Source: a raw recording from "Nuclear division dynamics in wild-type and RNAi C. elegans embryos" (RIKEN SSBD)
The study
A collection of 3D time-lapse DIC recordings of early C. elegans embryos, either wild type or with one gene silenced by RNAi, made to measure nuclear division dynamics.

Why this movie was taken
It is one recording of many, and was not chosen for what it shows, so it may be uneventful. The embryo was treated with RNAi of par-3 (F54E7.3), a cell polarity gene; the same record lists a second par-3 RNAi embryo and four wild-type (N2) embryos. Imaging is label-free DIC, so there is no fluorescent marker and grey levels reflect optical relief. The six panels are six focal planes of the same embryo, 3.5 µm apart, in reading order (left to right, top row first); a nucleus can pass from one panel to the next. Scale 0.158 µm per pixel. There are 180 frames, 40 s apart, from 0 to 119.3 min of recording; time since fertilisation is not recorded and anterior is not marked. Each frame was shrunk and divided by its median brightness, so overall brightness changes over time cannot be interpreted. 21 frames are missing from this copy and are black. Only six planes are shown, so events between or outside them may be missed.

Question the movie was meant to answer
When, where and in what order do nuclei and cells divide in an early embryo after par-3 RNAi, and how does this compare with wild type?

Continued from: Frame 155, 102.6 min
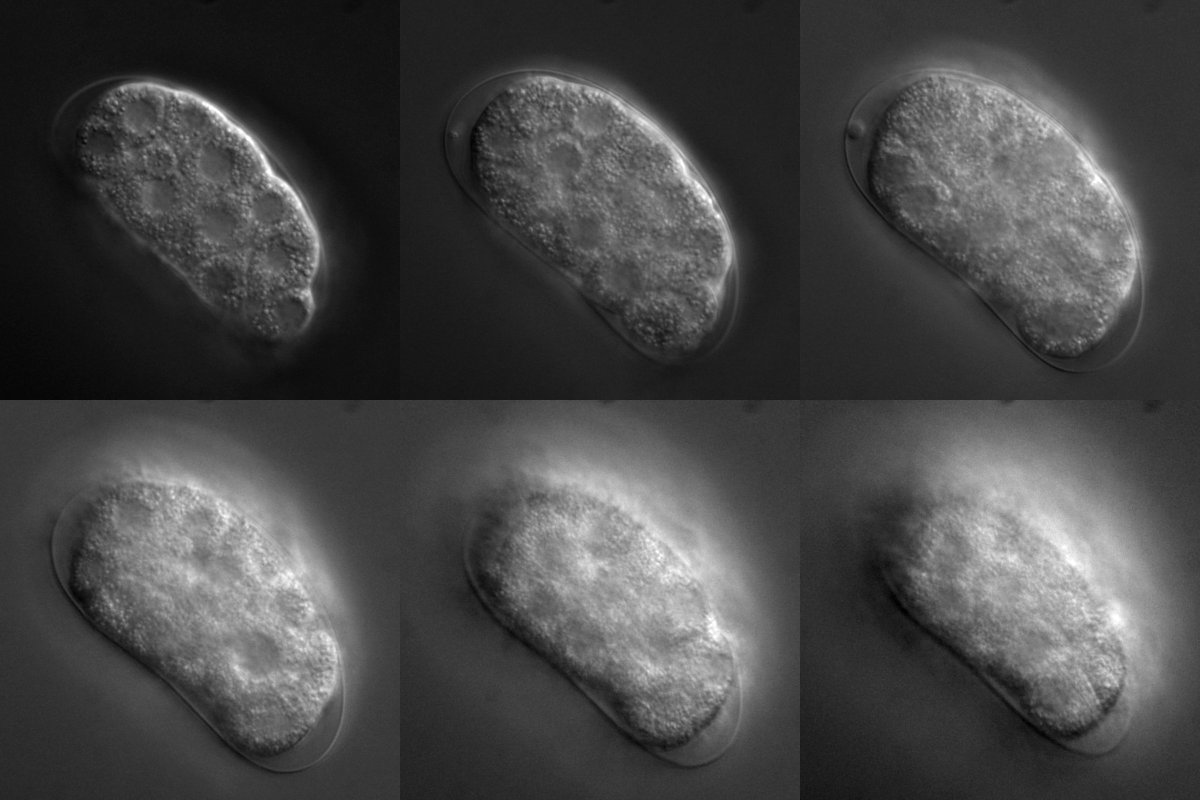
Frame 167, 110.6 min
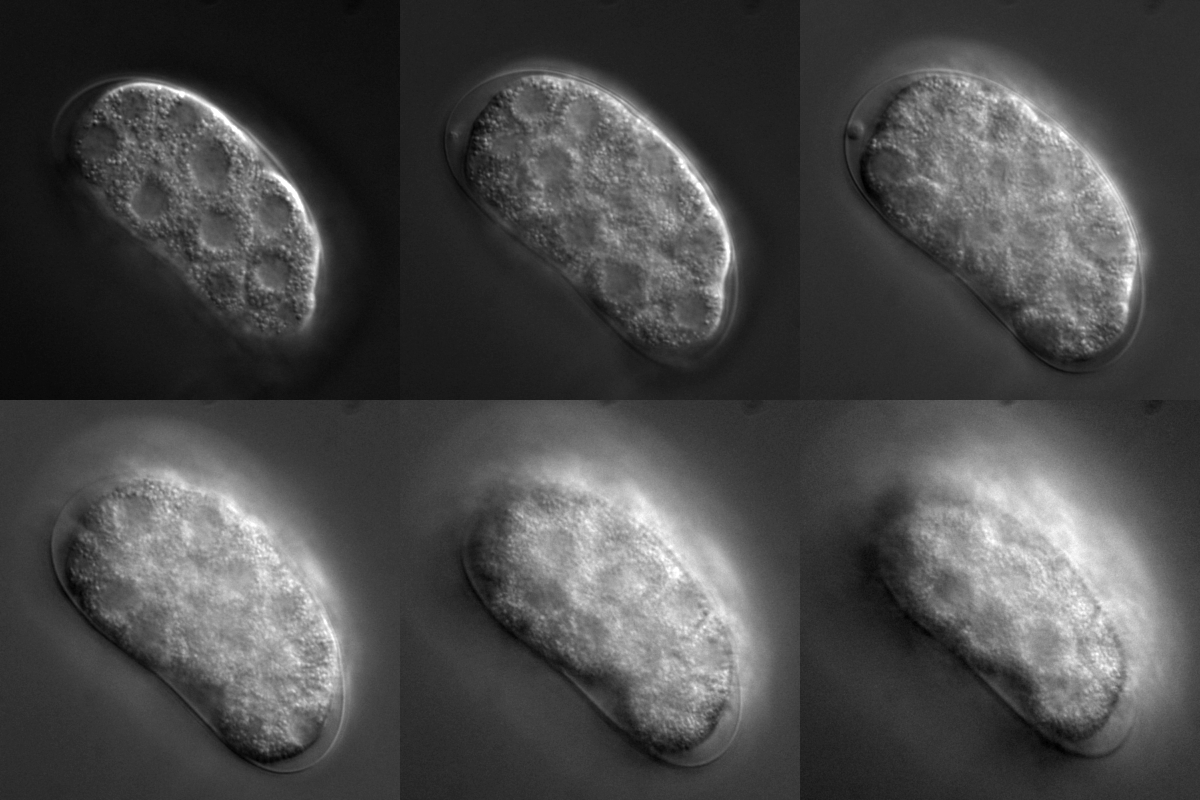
Most of the embryo is in a lengthening interphase, while the two delayed posterior cells enter mitosis alone. The shallow nuclei enlarge and sharpen, probably through nuclear import, and at 110.6 min they are intact from anterior to posterior. Their envelopes last broke down at about 86.6-89.3 min, so this cycle already roughly equals or exceeds the previous 22 min. Several round nuclei also become traceable in the deepest plane by 110.6 min, though drift could contribute.

At the posterior tip, the persistent nucleus loses its outline by 103.3-104.0 min, about 35 min after its last breakdown. A granular cell then rounds out behind new clefts at 104.6-106.6 min. By 108.6-110.6 min two nuclei lie at the tip at neighbouring depths, probably its daughters, so this was a real division, about 13 min after most others. The deep central posterior nucleus lasts until about 105.3 min and dissolves by 106.6 min, roughly 17 min behind the shallow cells; its daughters cannot be traced. Two posterior cells thus ran a cycle over half as long again as their neighbours', more than simple drift would readily explain, which favours some remaining lineage difference.

The small protruding cell noted at 101.3 min flattens back among its neighbours, where a large nucleus now lies, so its small profile was probably partly rounding.

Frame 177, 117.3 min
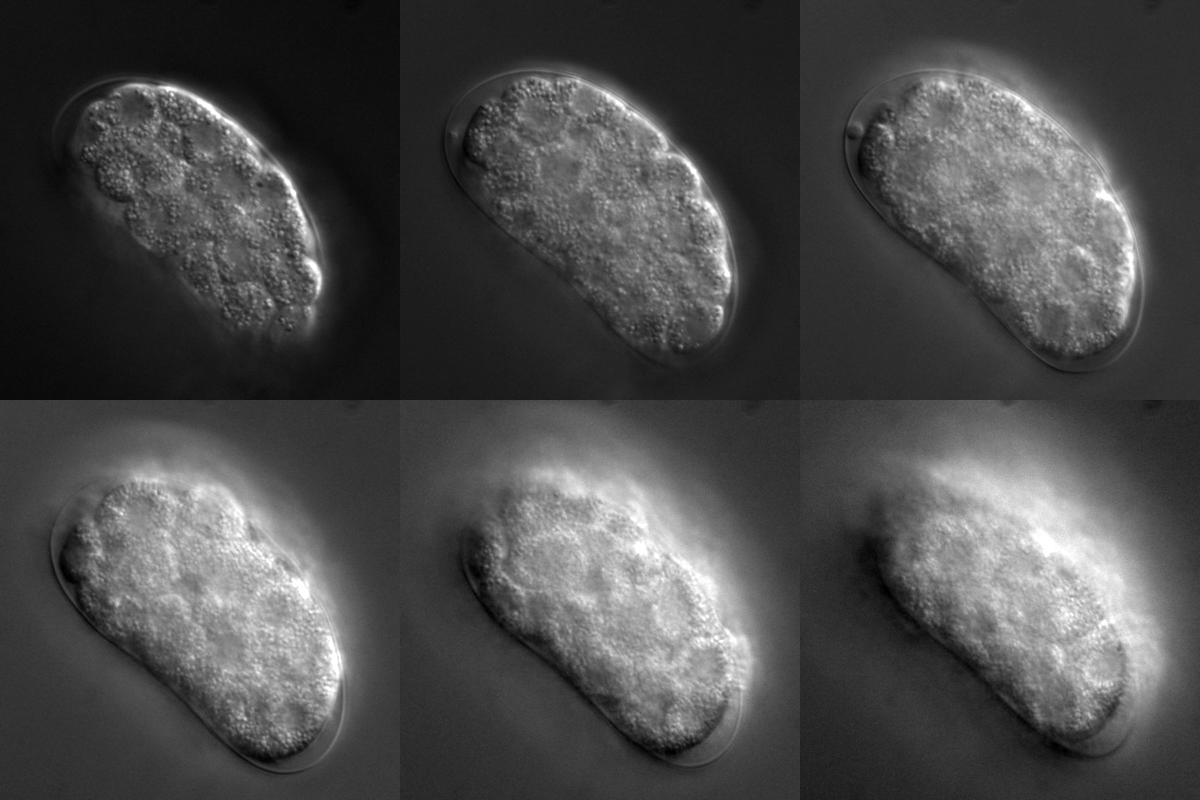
The embryo has entered another mitotic round, again led by most of its shallow cells, and some are probably now in cytokinesis. Shallow nuclei are intact at 112.0 min and mostly still visible, though softening, at 113.3 min; most outlines have dissolved by 114.6-115.3 min, about 24-28 min after their last breakdown against roughly 22 min before. The cycle therefore seems to be lengthening further. Not every shallow cell takes part yet: one at the anterior end keeps a round nucleus to about 116.6 min.

By 117.3 min cells round out along both flanks and at the anterior end, and new boundaries divide the shallow layer into smaller profiles. Mitotic cortical tension and contractile furrows probably both contribute, so not every cleft is a division.

Deeper and posterior cells are mixed. One tip nucleus, crisp at 115.3-116.0 min, has blurred by 117.3 min, while a deep anterior nucleus and deep posterior ones, including one near the convex flank, remain round. The lag, at least two minutes, is therefore not confined to the posterior. Late synchrony is clearly incomplete, and depth or lineage, not just position along the axis, may set the order.

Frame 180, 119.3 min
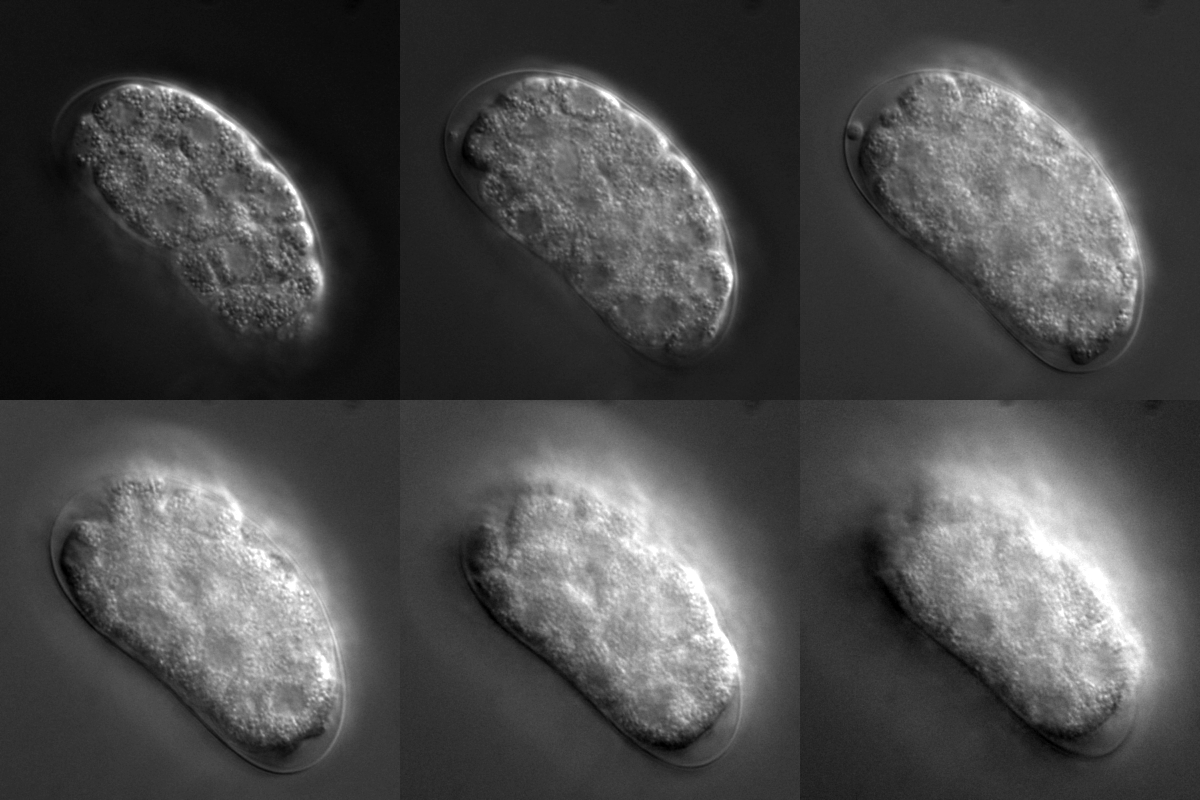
The shallow cells are finishing this mitotic round while deeper and posterior cells follow. In the shallowest planes, bounded smaller cells now hold clear zones, probably re-forming nuclei. The bulges along the concave flank have smoothed by 119.3 min, as expected when cortical tension falls after cytokinesis.

At the posterior tip, two neighbouring clear zones remain at mid-depth at 118.0 min. A cleft opens at the tip by 118.6 min, and a small profile protrudes there by 119.3 min, fitting rounding or a furrow, though two separate daughters cannot be confirmed. The deep posterior nucleus near the convex flank and a deep anterior one are still round at 118.0 min and then blur by 118.6-119.3 min, probably through envelope breakdown, although drift could contribute. That puts them at least three minutes behind the shallow cells.

The recording ends mid-round. The near-equal first division, lengthwise two-cell spindles and early near-synchrony strongly support effective PAR-3 loss. The few-minute lags could be drift, but the two posterior cells that divided only at about 103-107 min suggest that some difference between lineages remained.

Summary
A *C. elegans* zygote normally uses PAR polarity to make daughters that differ in size, spindle orientation and cycle time. After par-3 RNAi, this zygote still made a deep pseudocleavage furrow (1.3-5.3 min), and its pronuclei met just past mid-length (10.7 min). Its nuclear outlines were gone by 15.3 min, and a furrow at about 49% of the length (20.0-22.0 min) divided it almost equally. AB's nucleus broke down only about 40 s before P1's (30.7-31.3 min), with spindles lengthwise, and the furrows followed with the same lag (33.3-34.0 min). This left four cells mostly in a row (38.0 min), probably because cortical pulling was no longer patterned by PAR-3.

The four cells entered mitosis within about two minutes (46.7-48.7 min), AB daughters about a minute ahead, giving eight interphase cells by 55.3 min. Further entries came at about 64-67.3, 86.6-89.3 and 113.3-115.3 min. Cells rounded and notched apart in each mitosis, then flattened together, probably as cortical tension fell and adhesion spread. Two posterior cells stayed out of the round near 88 min and entered mitosis only at about 103-107 min. The recording ended mid-round.

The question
The movie answers partly. Through four cells, time, place and order are clear: a central first division (15.3-24.0 min), two lengthwise divisions nearly together (30.7-35.3 min), then four near-synchronous entries (46.7-48.7 min). Known wild-type embryos instead show a larger AB, a transverse AB spindle and P1 dividing about 2 min after AB [PMC7859328]. Two N2 recordings of the set agree for the first cycle: their pronuclei came together about two-thirds back, and two-cell nuclei lay farther posterior than here. From 64 min the anterior or shallow cells lead by roughly two to five minutes, and two posterior cells run a cycle of about 35 min or more against 22 min. Missing frames hide some onsets, deep blur prevents full lineage tracing or a sixteen-cell count, and later N2 cycles were not measured.

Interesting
First, the pseudocleavage furrow was deep (1.3-5.3 min), although PAR-3 loss has been reported to weaken it. Cortical contractility may be retained, or the knockdown partial. The furrow is clear; its cause is a guess. Imaging labelled myosin and PAR-3 together in several treated embryos would separate these.

Second, two posterior cells kept intact nuclei while their neighbours divided, then entered mitosis at about 103.3 and 106 min, and the tip cell gave two nuclei. Wild-type gut precursors also have a long cycle, 40-42 min [PMC4152275], so some lineage timing may survive PAR-3 depletion, through residual polarity or later signalling. I am confident of the tip cell's delay, fairly confident of the deep cell's, and not of either identity. Histone-labelled lineage tracing with gut and germline (PIE-1) reporters, compared with a par-3 null mutant, would test it.

Third, every early furrow cut in from one side, but the side changed: pseudocleavage and AB's furrow from the concave flank (3.3 and 33.3 min), the first cleavage and P1's furrow from the convex flank (20.7 and 34.0 min). The bent shell alone therefore does not set the direction; the site where ring contractility happens to concentrate may. With one embryo, confidence is low. Moulding embryos in straight and curved microchambers, with labelled myosin and anillin, would test this.

